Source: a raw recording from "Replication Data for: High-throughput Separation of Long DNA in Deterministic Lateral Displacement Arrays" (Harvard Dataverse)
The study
The authors pump purified, dye-stained DNA of different lengths through PDMS micropillar arrays (deterministic lateral displacement, a size-sorting method) and record its lateral position at inlet and outlet while varying DNA length, concentration and flow speed. There are no cells or enzymes.

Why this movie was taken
It is one of many recordings, each at one pressure, made to obtain lateral DNA distributions. Here 5 kbp fragments at 327 µg/mL are driven at a listed 1000 mbar (about 7300 µm/s in the gaps). Sample enters along one side, beside DNA-free buffer (5x TE, 3% beta-mercaptoethanol, Pluronic). The view is the outlet region; flow is inferred to run bottom to top. Grey is widefield fluorescence of YOYO-stained DNA; pillars are unstained (pitch about 18 µm, gaps 2.8 µm, row shift 1/50). 10x, 1.6 µm/pixel; 197 frames, 101.7 ms apart, 0 to 19.94 s, the whole recording; exposure 100 ms. Flow start time is unknown. DNA crosses many pillars per exposure, so single molecules are blurred and apparent motion may be aliased. Contrast is fixed, gamma 0.7; brightness cannot be compared between movies.

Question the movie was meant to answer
Where across the array width does the DNA lie at the outlet under these conditions, and does that distribution change during the recording?

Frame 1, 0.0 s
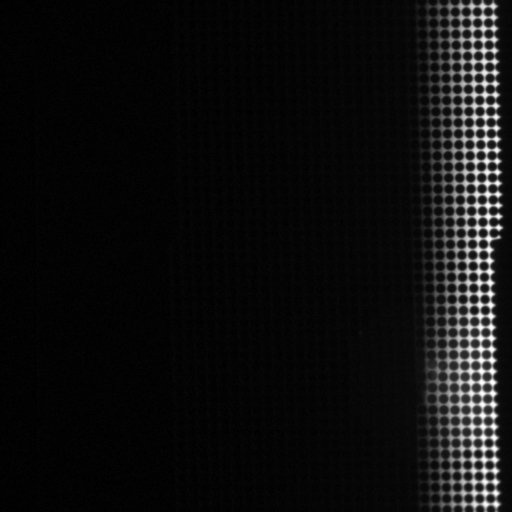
This is a passive physical sorter with no cells or enzymes: pressure drives stained 5 kbp DNA coils through rows of pillars, each slightly offset from the last. In such arrays, small coils generally zigzag along the mean flow, while objects above a critical size are bumped along the tilted pillar lines. The usual empirical rule for rigid spheres (PMC7770818) puts the cutoff here at roughly 0.6 µm, somewhat above a relaxed coil's diameter of about 0.4 µm (from a 0.22 µm radius of gyration for 5.9 kbp; PMC6432451). At 327 µg/mL, about twice the overlap concentration for that length, the coils should overlap without being entangled, so crowding, elasticity and stretching in the gaps could alter their paths. The recording asks where the DNA exits and whether that position holds.

DNA has already reached the outlet. It occupies about seven pillar columns (roughly 130 µm) beside one side wall, is densest there and thins inward; the rest of the visible array appears nearly DNA-free. The pillar lines lean away from that wall in the inferred flow direction, so the DNA probably entered on this side and was little displaced; reversed flow would instead imply strong displacement.

In the upstream half of the view, a roughly round patch some 240 µm across contains pillars that are no longer dark. It crosses the stream and reaches into the neighbouring DNA-poor array, ending sharply from one pillar to the next. Inside it, the faintest inner lane of DNA is briefly lost. A boundary that follows individual pillars suggests that pillar ends have come away from the facing wall, letting fluid pass over them.

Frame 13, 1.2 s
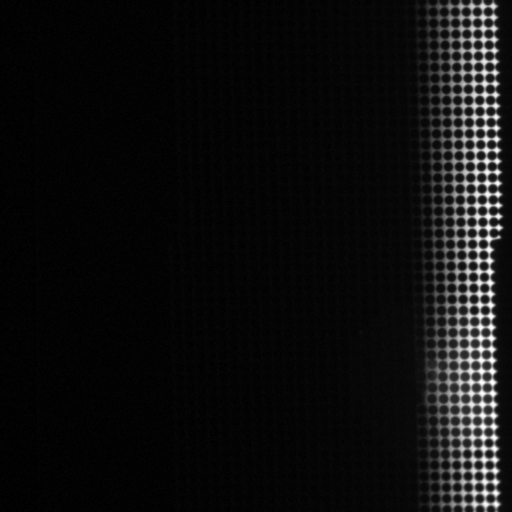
The DNA stream is holding a steady state: the band keeps the same width, the same dense side against the wall and the same inward fade throughout these 1.2 s, with no change beyond frame-to-frame flicker. At the listed gap speed, averaged over the wider spaces between gaps, DNA should cross this view in well under a second. The molecules seen now have therefore probably replaced those seen at the start, so a continuous supply is maintaining this profile rather than the same DNA sitting still.

The hazy patch and the lost inner lane stay fixed to the same pillars. That weakens the idea of a passing parcel of uneven DNA and favours a flaw in the device. In other pillar arrays, concentrated long DNA forms travelling density waves, but DNA whose contour is shorter than the row spacing did not (PMC10893274). A 5 kbp molecule is only about 1.7 µm long against an 18 µm spacing, so waves are not expected here, and none is evident; the 100 ms exposure could still blur fast ones away.

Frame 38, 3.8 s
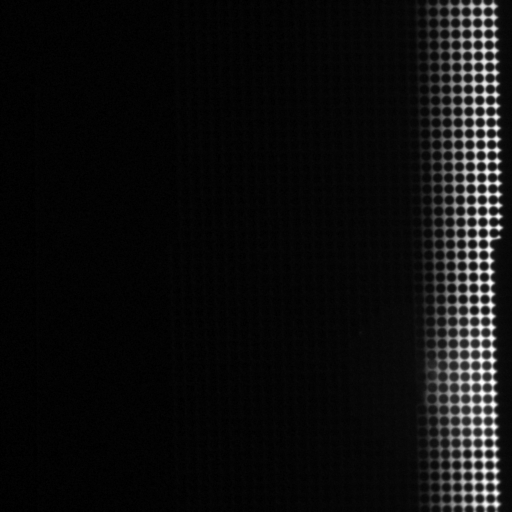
The DNA stream remains at steady state: over these 2.6 s its width, its dense side along the wall and its inward fade do not change beyond flicker. Because the DNA in view should have been replaced several times, the profile is probably set by the inlet supply and the array rather than by a slow build-up or drift.

The band's geometry adds a clue. Over the roughly 45 rows in view, the pillar lines shift sideways by almost one pitch, and the abrupt step at the wall is probably where the array adds a pillar column to compensate. Outside the hazy stretch, the DNA's inner edge stays roughly parallel to the wall instead of following the lines inward. If flow is as inferred, most coils are zigzagging, although a small bumped fraction could be hidden in the gradual fade.

The hazy stretch and its sharp inner edge stay put, further supporting a fixed defect or lodged material over passing DNA.

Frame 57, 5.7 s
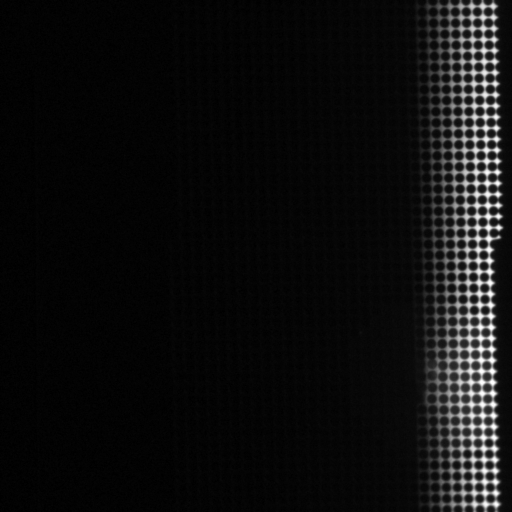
The DNA stream remains at steady state. Over these 1.9 s its total fluorescence changes by only a fraction of a percent and its width, dense side along the wall and inward fade look the same, so supply, flow and lateral spreading still appear balanced, with no sign of a growing clog or a travelling density wave.

The fixed patch gives a clue about its own cause. Within it, about five rows in from its upstream border, the faint innermost lane of DNA stops abruptly, while the next lane toward the wall is brighter than elsewhere; farther downstream the lost lane fades back in over several rows. DNA is therefore probably being steered sideways by one column and then returned, as if the flow bends near something at the patch's centre. Two pillars at the stream's inner edge, beside that spot, glow more than others in equally sparse lanes. A grain of debris propping the pillars away from the facing wall would fit both the sideways bend and the glow; a collapsed channel would not, because it would squeeze fluid out rather than let DNA over the pillars.

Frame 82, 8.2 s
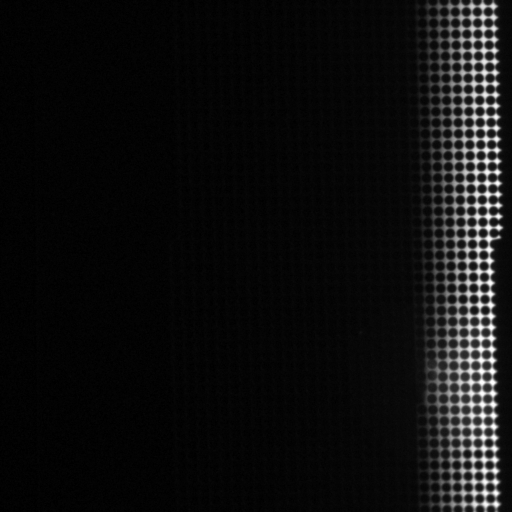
The DNA stream remains at steady state. Over these 2.5 s the whole band's fluorescence changes by about 0.3% and its width and dense side along the wall are unchanged, although the DNA in view has probably been replaced several times. This extends the evidence for a stable outlet position, with no travelling density wave slow enough to be seen at this exposure.

The disturbed patch is equally stable: the innermost lane breaks off and returns at the same rows, and the two glowing pillars neither brighten appreciably nor spread. If material is lodged there, it is not visibly capturing more DNA. The glow also shows no dimming, staying within about 2%. Pillars throughout the patch share it, and the glow is stronger where the surrounding lanes carry more DNA. Both points fit DNA passing over lifted pillar ends and being renewed with the stream. Lack of bleaching alone would not prove this, since β-mercaptoethanol in the buffer slows it.

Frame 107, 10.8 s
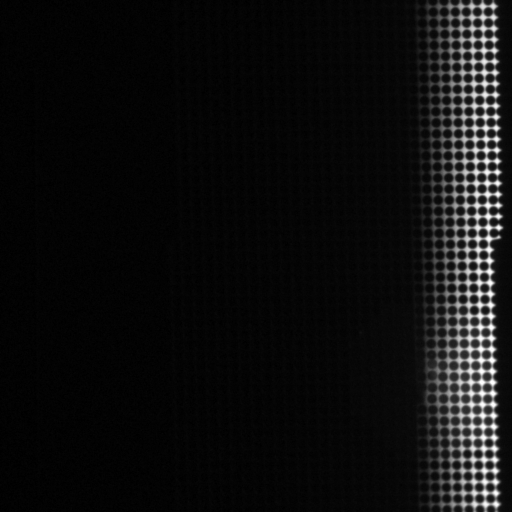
The DNA stream is still at steady state: over these 2.6 s its width and dense side along the wall do not visibly change. Its faint inner lanes have strengthened very slowly, by about 3% since the start, which corresponds to the inner edge moving by less than half a micrometre, far below one pillar column. More than halfway through the recording there is no meaningful drift, and the disturbed patch and its two glowing pillars are unchanged.

A rough estimate helps explain the shape. A dilute 5 kbp coil diffuses at a few µm²/s, so while crossing this view it should spread only about 2 µm sideways, a small fraction of the pillar pitch. The fade across several columns was therefore probably created mostly upstream, by the inlet and by spreading along the array. Recordings of the same concentration at this outlet agree that time in the array matters: the stream is about twice as wide at 20 mbar as here.

The same limit constrains the lost lane: diffusion is too slow to refill it within several rows, so streamlines that bend around the disturbed spot must carry the DNA back.

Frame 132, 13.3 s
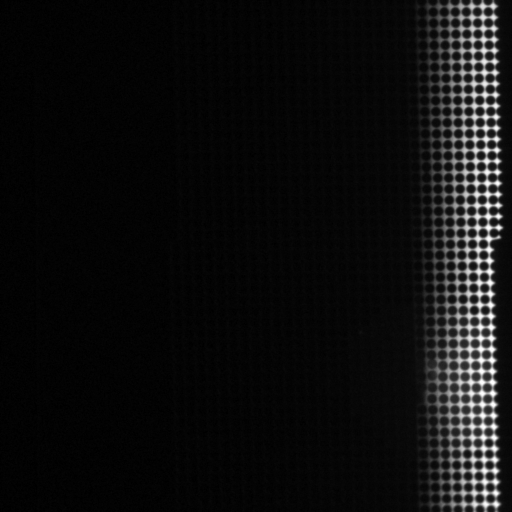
The DNA stream remains at steady state. Over these 2.5 s its width, its dense side along the wall and its inward fade change no more than flicker, and the disturbed patch with its two faintly glowing pillars is unchanged.

That steadiness is informative because the coils are probably far from relaxed. At the listed speed, shear in a 2.8 µm gap should reach several thousand per second, whereas a dilute 5 kbp coil likely needs about a millisecond or more to recoil, and longer when crowded. Coils should therefore be stretched or tumbling in the gaps, so the relaxed diameter is a poor guide to how they sort. In other arrays such elastic stress makes flow fluctuate, but those waves were seen with long DNA and not with molecules shorter than the row spacing (PMC10893274). Even fully stretched, 5 kbp DNA spans about a tenth of one row here, so stretch in one gap probably cannot couple to the next. The absence of slow sideways wandering fits that; fluctuations averaged out within each exposure are not excluded.

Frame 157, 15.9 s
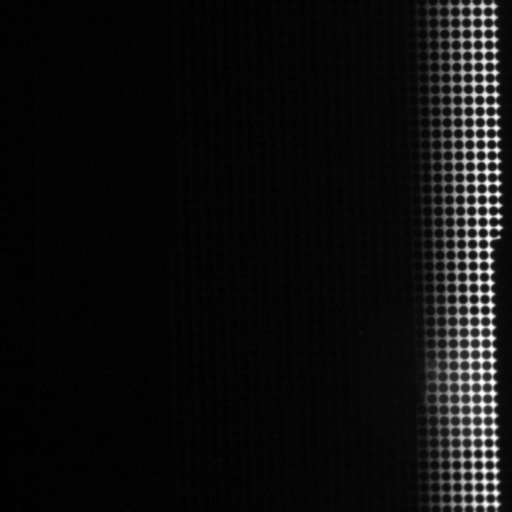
The DNA stream remains at steady state. Over these 2.6 s its width, its dense side along the wall and its inward fade change no more than flicker, so roughly 16 s of recording now give the same outlet position.

The fixed haze marks a patch of damaged array rather than a property of the DNA. The pillars look greyer across the whole width of the stream, up to the wall, and a very faint veil extends into the neighbouring region that carries almost no DNA. Both end at one rounded border that steps from pillar to pillar, with normal dark pillars just outside. Light scattered from outside the flow plane would be blurred and would not respect pillar outlines, so detached pillar ends with fluid passing over them fit best. The same patch, with nearly the same border, appears at this outlet in recordings at 10 to 1000 mbar and with tenfold less DNA, so neither this pressure nor crowding causes it. The lateral distribution is best read away from this patch.

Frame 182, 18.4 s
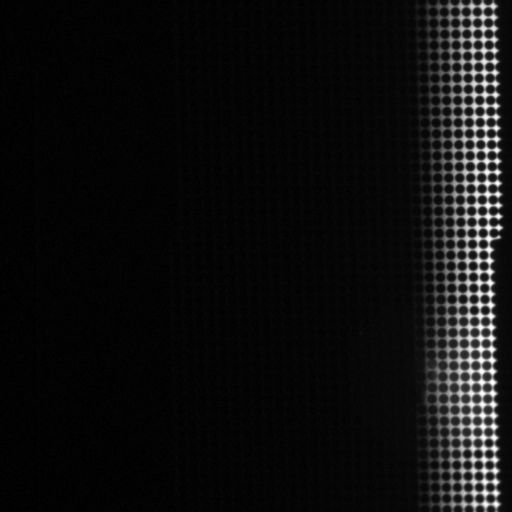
The DNA stream remains at steady state. Over these 2.5 s its width, its dense side along the wall and its inward fade change no more than flicker, and the hazy stretch with its two faintly glowing pillars stays fixed.

With the recording nearly over, both parts of the question have an answer: the DNA leaves in about seven pillar columns beside the wall, and that distribution holds for more than 18 s, probably through many replacements of the molecules in view. If flow is as inferred, crowded and probably stretched 5 kbp coils still mostly zigzag at this pressure.

Two limits remain. The outlet alone cannot give the net displacement, which needs the matching inlet profile. The densest lanes also look close to display white, so small changes in DNA there could be hidden. Fluctuations faster than the exposure, or drift over minutes, are not excluded.

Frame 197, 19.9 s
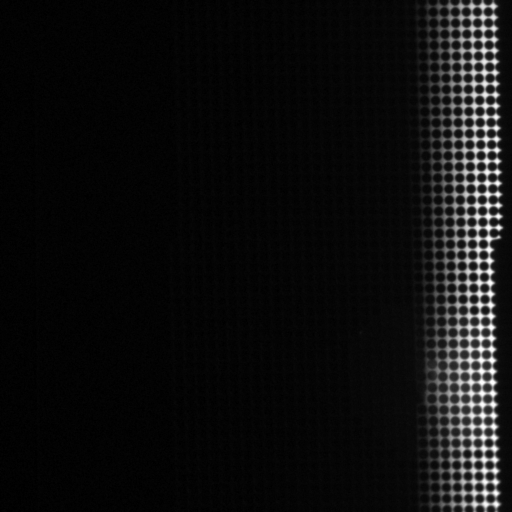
The DNA stream ends the recording at the same steady state: in this last 1.5 s its width, dense side along the wall and inward fade change no more than flicker. The hazy patch and its two glowing pillars also stay fixed. At the estimated transit time, the DNA in view has probably been renewed dozens of times in 20 s, so the inlet supply and the array are holding one outlet profile.

Over the whole recording the stream's total fluorescence stays within about 1% and its centre within 0.2 µm. The fainter inner lanes, which are not near display white, rose by about 3% up to roughly 13 s and then fell back about halfway; they show no net dimming under continued illumination. That is compatible with constant renewal, with β-mercaptoethanol in the buffer also slowing bleaching. The small rise and fall could be supply, focus or lamp output, and it does not change which columns carry the DNA.

The movie therefore answers where the DNA lies and shows no meaningful drift. That the coils mostly zigzag remains an inference from flow direction and pillar tilt, to be tested against the inlet profile.

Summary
Pressure drives YOYO-stained 5 kbp DNA through a passive pillar array, where each coil either zigzags with the mean flow or is bumped along the tilted pillar lines. DNA had already reached the outlet at 0.0 s, in about seven pillar columns (roughly 130 µm) beside one wall. It was densest at the wall and faded inward, with the neighbouring array nearly DNA-free. This profile held through 3.8, 10.8 and 15.9 s to 19.9 s: total fluorescence stayed within about 1% and the stream's centre within 0.2 µm. At the listed speed, the DNA in view was probably replaced dozens of times, so a continuous supply maintained the pattern. If flow is as inferred, the pillar lines lean away from the wall the DNA hugs, and the stream's inner edge follows the wall rather than those lines, so most coils are probably zigzagging. At about twice the overlap concentration for this length (PMC6432451) they should be crowded but not entangled, and are expected to stretch in the gaps; neither state is resolved here. A round patch of pillars upstream, about 240 µm across, let DNA glow over the pillars and briefly diverted the innermost lane; it stayed fixed throughout.

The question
At the outlet, the DNA lies in about seven pillar columns beside one wall, densest at the wall, with no separate displaced band visible. The distribution does not visibly change: the frames at 0.0, 3.8, 10.8, 15.9 and 19.9 s show the same width, inward fade and inner edge. The only measurable change is a 3% rise in the faint inner lanes up to about 13 s, half lost by the end, equivalent to less than 0.5 µm of edge movement. The movie answers both parts clearly for these 20 s, at the level of lane position. Exact proportions are less certain, because the two lanes nearest the wall are often at display white and the damaged patch distorts the local profile. It cannot show net displacement, which needs the matching inlet recording, or exclude fluctuations faster than 100 ms or drift over minutes.

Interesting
First, no travelling waves or wandering appear, although concentrated long DNA forms density waves in other arrays. In that work, DNA shorter than the row spacing formed none (PMC10893274), and 5 kbp DNA is about 1.7 µm long against an 18 µm row, so length is the likely reason. I am confident that slow fluctuations are absent, but not fast ones. Millisecond exposures and a DNA-length series would test this.

Second, the inward fade depends on speed more than on crowding. At this outlet the stream is nearly as narrow with tenfold less DNA at the same pressure and at 500 mbar with the same DNA, but about twice as wide at 20 mbar. Longer time to diffuse at slow flow would fit, as would less-deformed coils being bumped a little more; the outlet alone cannot separate these. The fade left at 1000 mbar probably comes from the inlet or from dispersion. Matched inlet profiles would help.

Third, the hazy patch ends from one pillar to the next and reaches into the DNA-poor array, which argues against scattered light. It appears on nearly the same pillars in the recordings at 10, 20 and 500 mbar and in the dilute one at 1000 mbar. Pillar ends detached from the facing wall, perhaps propped up by debris near the patch's centre, are the most likely cause, though this was not seen directly. Brightfield images, focus stacks and a buffer flush would test it; DNA that stays after flushing would be stuck.

